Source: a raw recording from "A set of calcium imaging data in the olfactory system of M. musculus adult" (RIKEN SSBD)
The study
In vivo two-photon GCaMP imaging at several stages of the adult mouse olfactory system, comparing activity during nasal airflow with activity during odors at several dilutions.

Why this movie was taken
It is one trial of a concentration series (butyric acid 1:100, 1:900 and 1:2700, 'Hex' 1:900, and a no-odor blank). Here the odor is butyric acid 1:2700, as inferred from the file label. The mouse is tracheotomized, with artificial sniffing at one cycle per 0.6 s (inferred). GCaMP3 (brighter when calcium rises) is in olfactory bulb mitral/tufted cells, inferred to be dendrites in glomeruli. Both panels show the same 509 x 24 µm strip, 0.66 µm per pixel. Top: gray fluorescence, lightly smoothed. Bottom: dF/F against the mean of 48-53 s, blurred by 4 µm: black no change, red +30%, yellow +80%, white +150% or more, blue -25%, cyan -50%. 207 frames, each the mean of 3 scans, 0.106 s apart, cover 48.0-69.8 s of a 73 s recording. Stimulus times are not recorded; odor onset near 55 s is inferred from sampled trials of the series. There is no breathing trace and no motion or bleaching correction; detector offset is not subtracted.

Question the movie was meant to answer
Does fluorescence in this strip change around the time of the odor at this dilution and, if so, where, when and in which direction?

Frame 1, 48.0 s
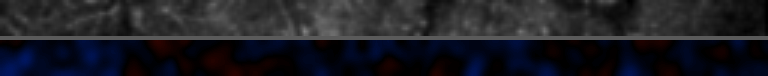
Mitral and tufted cells, the output neurons of the olfactory bulb, are the likely source of the signal here, probably through their apical dendrites in glomeruli. Each glomerulus normally receives axons from sensory neurons sharing one odorant receptor. Their glutamate depolarizes the tufts, calcium enters, and GCaMP3 brightens. Periglomerular and short-axon cells inhibit these tufts and the sensory terminals, so an odor can raise calcium in some glomeruli and lower it in others. Because the tracheotomy separates nasal airflow from breathing, artificial sniffs draw the air. In other work, airflow alone drives some sensory neurons, which are also mechanosensitive, so the baseline need not be silent. The trial asks whether butyric acid at 1:2700, the weakest dilution in the series, adds to or subtracts from that activity.

The tissue is now in its pre-odor state. Resting GCaMP3 shows textured neuropil with a few fine bright processes, interrupted by dark gaps that may be glomerular borders or blood vessels. Calcium sits close to its baseline mean: small patches deviate weakly in both directions, with one end of the strip slightly low. This frame belongs to the baseline period, and one 0.1 s sample cannot separate sniff-locked activity from noise or slight movement.

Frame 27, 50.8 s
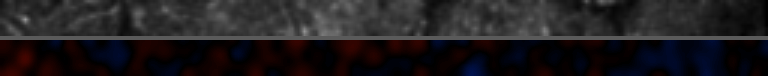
The mitral and tufted cells already follow the artificial sniff before the expected odor. In the neuropil at one end of the strip, where the fine processes run, GCaMP3 rises every 0.6 s, at 49.0, 49.6, 50.1 and weakly at 50.8 s. The 49.0 s wave is the largest, about 11% above the baseline mean across the region and nearly 20% toward the neighbouring dark gap, where it stops; the later waves reach only 2-6%. Each fades within about 0.3 s, as GCaMP3 can (its decay took about 0.2 s in heart cells, PMC4630588). A shared depolarization of dendrites in one compartment, perhaps a glomerulus, would give this pattern.

The rest of the strip carries the same rhythm more weakly, and the neuropil next to the central dark gap peaks about 0.1 s ahead of the fine-process region. Airflow alone can pace mitral/tufted cells in rats (PMC3027679), so mechanosensitive input is a likely drive; sideways tissue movement is far too small to explain it, but movement in depth could add to it. By 50.8 s all regions are near their means. Any odor response must exceed or outlast these sniff waves.

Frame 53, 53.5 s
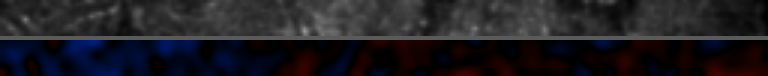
The mitral and tufted cells stay in their pre-odor state: calcium follows each sniff around its mean with no sustained response. In the neuropil with the fine processes, GCaMP3 peaks at 51.4, 52.6 and 53.1 s, about 4-6% above the mean, and falls to 3-7% below it in the troughs between, the deepest at 52.2 s; one wave, near 52.0 s, barely rises. The neuropil past the central dark gap carries the same 0.6 s rhythm, usually smaller, and its 53.0 s wave reaches about 5%, with one small patch brighter. By 53.5 s that region is already rising again while the fine-process region is still in its trough, so neighbouring compartments keep slightly different sniff phases.

Airflow-driven glutamate release, cut short by local inhibition, could produce such waves, and different receptor types or places in the nasal cavity could set the phase. Slight movement in depth with each sniff is not excluded. The 49.0 s rise was therefore an unusually large member of a regular series rather than a separate burst.

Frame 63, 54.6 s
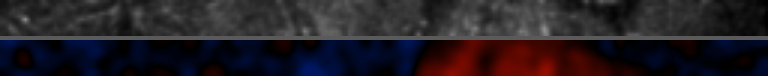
Mitral/tufted dendrites in one compartment have probably begun to respond to butyric acid. Within one 0.1 s frame ending at 54.6 s, GCaMP3 rises about 11%, and 15% in places, across the neuropil just past the central dark gap, more than twice the size of that region's earlier sniff waves. The rise starts sharply at the gap and fades toward the next, spanning roughly 120 µm, so one large glomerulus or two neighbours may be receiving shared sensory glutamate. The rest of the strip is 0-5% below its mean, which argues against a strip-wide focus shift. That weak dip falls where the sniff trough is due and is not evidence of lateral inhibition.

Before this, the fine-process neuropil only follows the sniff, with 2-3% waves at 53.7 and 54.2-54.4 s and a dip at 54.0 s. The new rise fits the inferred odor onset, but must persist to rule out a spontaneous burst.

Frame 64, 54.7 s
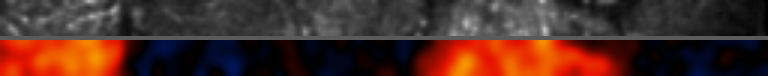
Mitral/tufted dendrites in a second compartment now join the first, so the probable odor response involves at least two glomerular territories. In the fine-process neuropil, GCaMP3 jumps within one 0.1 s frame from slightly below baseline to roughly 40-55% above it, far exceeding the 49.0 s sniff wave. The compartment past the central dark gap, which started one frame earlier, climbs from about 11% to a similar 40%. The neuropil between them stays near its mean, which makes a strip-wide focus shift unlikely and fits separate receptor-specific inputs.

Processes across the fine-process compartment brighten together, with the rise ending at its dark border, as expected if tufts share sensory glutamate. In slice work, external tufted cells spread excitation by glutamate spillover and can occasionally trigger a glomerulus-wide, long-lasting depolarization (PMC8664379), which might explain the abrupt jump. The lag may reflect weaker receptor activation, a later sniff phase or early local inhibition. Neighbouring regions show no suppression beyond baseline fluctuation.

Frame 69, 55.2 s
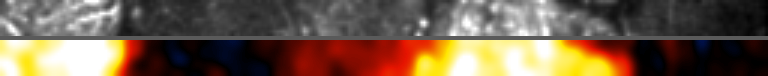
Butyric acid now very probably drives strong calcium entry into mitral/tufted dendrites of both responding compartments: the rise has outlasted a full pre-odor sniff wave and dwarfs all of them. The fine-process dendrites climb fastest, from about 40% above baseline to roughly 100% in one frame and past 150% in places by 54.9 s, then nearly level off. The compartment past the central gap gains calcium steadily, to about 130% on average, with puncta at or past 150% by 55.2 s. The later starter overtook the earlier one, which weakens my suggestion that its lag meant weaker receptor activation. The slowing may reflect local inhibition or calcium entry balanced by clearance.

The middle neuropil nearest the second compartment also rises, to about 10% by 54.9 s, pauses, then steps to 20-30% beside the gap at 55.2 s, about one sniff later. Weaker sensory input boosted by a second sniff, or out-of-focus light, could explain this. A thin process at the far edge of the second compartment joins as well, reaching about 27%. The remaining neuropil stays near baseline, without clear suppression.

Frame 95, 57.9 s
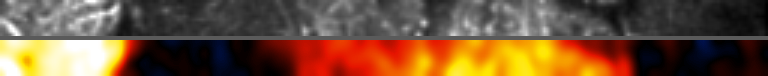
Three glomerular territories now appear to respond to butyric acid, each with its own time course, and each sniff stamps its own wave on them. Nearly 3 s of elevated signal means calcium keeps entering these mitral/tufted dendrites. The fine-process dendrites peak every 0.6 s with little loss of height, averaging 130-140% above baseline and past 150% in places, while the troughs deepen from about 126% at 55.7 s to 104% at 57.5 s. The compartment past the central gap instead runs down, from about 130% to 65-75%, with its waves falling roughly between those of its neighbour. Sensory adaptation or growing inhibition of its terminals and tufts could explain this; bleaching alone would not spare the neighbour.

The middle neuropil climbs to roughly 40% by 56.6 s, with a fairly sharp far edge, while the second compartment is falling. Out-of-focus light from that neighbour, which I suggested earlier, is therefore unlikely to be the main cause; weaker or slower sensory input fits better. Its later drops and rises are sniff waves, nearly in step with the fine-process dendrites. The thin process at the far edge of the second compartment holds near 25-35% and does not follow its decline, so it is probably a separate dendrite. The flanking neuropil stays near baseline, without clear suppression.

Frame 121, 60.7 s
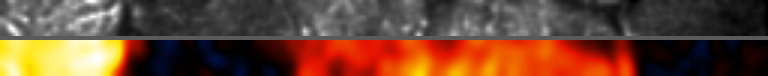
Butyric acid still appears to drive all three territories about 6 s after the first rise, and artificial sniffing paces each one at its own phase. The fine-process dendrites swing between about 95% and 130% above baseline and the middle neuropil between about 15-25% and 40%, together, every 0.6 s, the middle leading by about 0.05 s. The compartment past the central gap swings between about 45% and 65% and peaks roughly 0.27 s after the fine-process dendrites, nearly half a cycle out of step.

These opposite changes argue against bleaching or a uniform brightness change. Artificial-inhalation imaging elsewhere finds that mitral and tufted cells differ in onset, peak time and duration within one preparation (PMC6597857), so sensory input or inhibition arriving at different sniff phases could explain them. Averaged over whole sniffs, the second compartment has still fallen from about 120% to 50%, a real run-down from adaptation or inhibition, while the fine-process dendrites have lost only about a fifth. The last wave at 60.7 s is a little lower in both the fine-process and middle territories. The flanking neuropil stays at its baseline mean.

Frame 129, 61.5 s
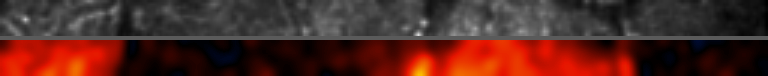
Calcium entry into the mitral/tufted dendrites now falls sharply, probably because butyric acid has stopped reaching the nose. The fine-process dendrites drop from about 114% over baseline at 60.8 s to 30% by 61.5 s, passing straight through 61.3 s, when the next sniff wave was due. The fall halves about every 0.3 s, somewhat slower than GCaMP3 alone (its decay took about 0.2 s in heart cells, PMC4630588), so their input weakened sharply but probably not all at once. The middle neuropil falls from about 28% to 10-15% by 61.0 s, which begins as an ordinary sniff trough, but it too misses its next full wave and sinks to about 7%.

The compartment past the central gap still makes one wave, to about 58% at 61.2 s, before slipping to roughly 32%. This repeats its opposite phase and argues against a common focus change. Its sensory axons may be driven later in each sniff, or its input may outlast the others. The missing wave favours odor offset, about 6.5 s after the response began; the other odor trials of the series also fall about 6.3 s after their onsets.

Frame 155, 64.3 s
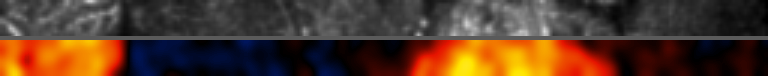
Mitral/tufted dendrites in two territories stay active after the apparent end of odor, while the middle territory has lost its response. The fine-process dendrites, down to about 30% above baseline, climb again to 57-61% by 62.4-63.6 s and then ripple between about 40% and 60%, still ending sharply at their dark border. Past the central gap, calcium bottoms near 26% at 61.7 s and then rises and falls with every sniff, the peaks growing from 45% to 62-64% and each next trough still clearly above baseline. GCaMP3 decay cannot explain these recoveries, so both territories are being driven anew. In other bulb imaging, some odor-evoked glutamate signals likewise return only slowly after offset (PMC8059884), and incomplete clearance from the nose can leave small after-responses (PMC6597857).

The middle neuropil falls to baseline by 62.3 s and stays near it, as expected if its weaker input fails first. The thin process at the far edge of the second compartment also fades, from about 25% to 5% by 62.9 s, although that compartment is recovering, which supports a separate source. The neuropil beyond it is slightly raised, by 5-11% from 61.8 to 62.6 s; a similar late rise in other trials warns against calling it odor-specific. The neuropil beside the fine-process compartment stays within a few percent of its mean, so suppression remains unproven.

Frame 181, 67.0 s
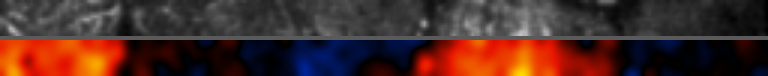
Sniffing keeps driving calcium into mitral/tufted dendrites of two territories, with no clear run-down past the central gap, perhaps because butyric acid lingers in the mucus or because these circuits stay excited. Both follow every 0.6 s sniff. The fine-process dendrites peak at 53-59% above baseline, at 64.7, 65.4, 66.0 and 66.5 s, with troughs sinking from about 40% to 35%. Past the central gap, calcium peaks at 65-72% about 0.2 s after each of those peaks and falls to about 40-45% between them.

The second compartment now peaks roughly in step with the faint waves of the non-responding neuropil, whereas the fine-process dendrites peak when those waves are low. Inhaled clean air suppresses some mitral and tufted cells in other work, perhaps by flushing out odor or through inhibition (PMC6597857); something similar might be trimming the fine-process response on each sniff, though this is a guess.

The middle territory no longer responds; its far part lies about 5-6% low on average, perhaps from inhibition or reduced airflow drive, though slow drift is possible. The neuropil beside the fine-process compartment is at its mean.

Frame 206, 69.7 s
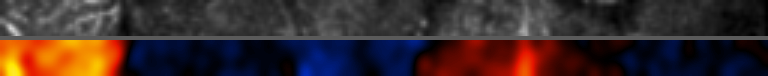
Mitral/tufted dendrites in two territories remain active about 15 s after the response began, but their sniff rhythm has just been broken. Past the central gap, GCaMP3 peaks every 0.6 s at 64-72% over baseline, at 67.4, 68.0, 68.5 and 69.2 s, with troughs near 36-40%. The last trough, due near 69.6 s, instead continues downward to about 16% at 69.7 s, the lowest since onset. The fine-process dendrites had been weakening, with peaks near 38-42% and troughs near 24%; now they keep rising to 54%, beyond their recent peaks. Both could follow if one sniff failed or came late: the second compartment would lose its drive, while the fine-process dendrites would escape the brief drop that each sniff brought. Opposite changes argue against strip-wide motion.

The final drop is about as fast as GCaMP3 decays, so input had nearly ceased. One thin process in the falling compartment stays near 33%, about twice its surroundings; it has stood 10-15% above its neighbours since about 65 s, so it is perhaps a dendrite of a separately driven cell. The far part of the middle territory is 7-10% low, so local inhibition is possible, though drift is not excluded.

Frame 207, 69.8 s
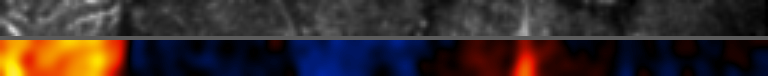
Mitral/tufted dendrites past the central gap continue losing calcium, while the fine-process dendrites slightly extend their rebound to about 58% over baseline, their highest since 64.7 s. Across most of the falling compartment, GCaMP3 drops within one frame from about 16% to 11%, and the edge beside the gap reaches baseline, so its input has not resumed although its next sniff peak was due. From 64% at 69.2 s the fall has a time constant near 0.3 s, slower than GCaMP3's own decay of roughly 0.2 s in heart cells (PMC4630588), so loss of input alone could produce it without a focus shift.

The thin process there does not follow: it holds near 33% and stands out more sharply only because the neuropil around it fades. That fits a separately driven cell with longer-lasting calcium, or a thicker dendrite that clears calcium more slowly.

The middle territory is now about 9% low, after sinking a few percent as the second compartment fell; withdrawal of shared airflow drive, inhibition and drift remain possible. The movie ends within this interruption, so it cannot show whether the sniff rhythm returns or the second compartment is recovering from the odor.

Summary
Olfactory sensory axons sharing a receptor release glutamate onto mitral/tufted dendrites within a glomerulus; calcium enters and GCaMP3 brightens, while local interneurons restrain both partners. Before the odor, these dendrites follow each 0.6 s artificial sniff by a few percent, once by about 11% (49.0 s), probably driven by airflow. Calcium rose past the central gap at 54.6 s, and the fine-process dendrites followed by 54.7 s, exceeding 150% over baseline in places by 54.9 s. The middle neuropil joined more weakly, peaking near 40%, as did a thin process at the far edge of the second compartment, near 25-35%. The fine-process response held while the second compartment ran down from about 130% to 50%, and each sniff stamped waves on both, nearly half a cycle apart. From 60.8 s calcium fell steeply, probably at odor offset, about 6.5 s after onset. The middle neuropil and far-edge process returned to near baseline by about 63 s. The other two rose again and kept swinging with each sniff between roughly 25% and 70%, an after-response perhaps sustained by lingering odor. At 69.3-69.8 s the rhythm broke: the second compartment fell to about 11%, apart from one process, while the fine-process dendrites rose to about 58%.

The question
Yes. Fluorescence clearly increases around the inferred odor onset, in three restricted territories and one thin process: the region past the central gap and the fine-process compartment (from 54.6-54.7 s, with after-responses lasting to the end), the middle neuropil (from about 54.9 s, lost by 62 s) and the far-edge process (to about 63 s). The 54.6, 57.9 and 64.3 s frames show this against the near-baseline 48.0 s frame. The blank trial shows only sniff ripple and a slow rise of 10-15% in the fine-process region, so airflow alone does not explain the response. Direction is upward; the middle territory later lies 5-9% low, but drift prevents calling this suppression. Attribution to butyric acid is strong though not proven: stimulus times are unrecorded, the dilution is inferred from the label, and each condition was compared in a single trial.

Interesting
1. Dilution changes which territories respond. In the sister trials the neuropil beside the fine-process compartment, silent here, rises by 80-90% at 1:100 and about 50-60% at 1:900, while the region past the central gap responds most at 1:2700, less at 1:900 and hardly at 1:100. Rising inhibition between glomeruli can make sensitive ones respond less at high concentration (PMC11908152, a preprint); adaptation or odor carried over between trials could also contribute. The difference is clear, with one trial each; the cause is uncertain. Test: repeat the series in random order, then image sensory terminals and block inhibition.

2. The two lasting territories swing out of step at every sniff, by 0.27 s during the odor and about 0.2 s afterwards. Their sensory inputs may arrive at different phases, or inhibition may link them. The phase difference is certain; the cause is not. Test: record airflow, average by sniff phase, then insert single missed sniffs, which might reproduce the opposite changes at 69.3-69.8 s.

3. Both lasting territories rise again after the apparent offset. The fine-process region does so in all three butyric acid trials, whereas the region past the gap goes about 10% below baseline after Hex. Lingering odor could explain the after-response, but persistent circuit activity is possible. The recovery is clear; its cause is not. Test: measure odor clearance beside a glutamate reporter in the sensory terminals.

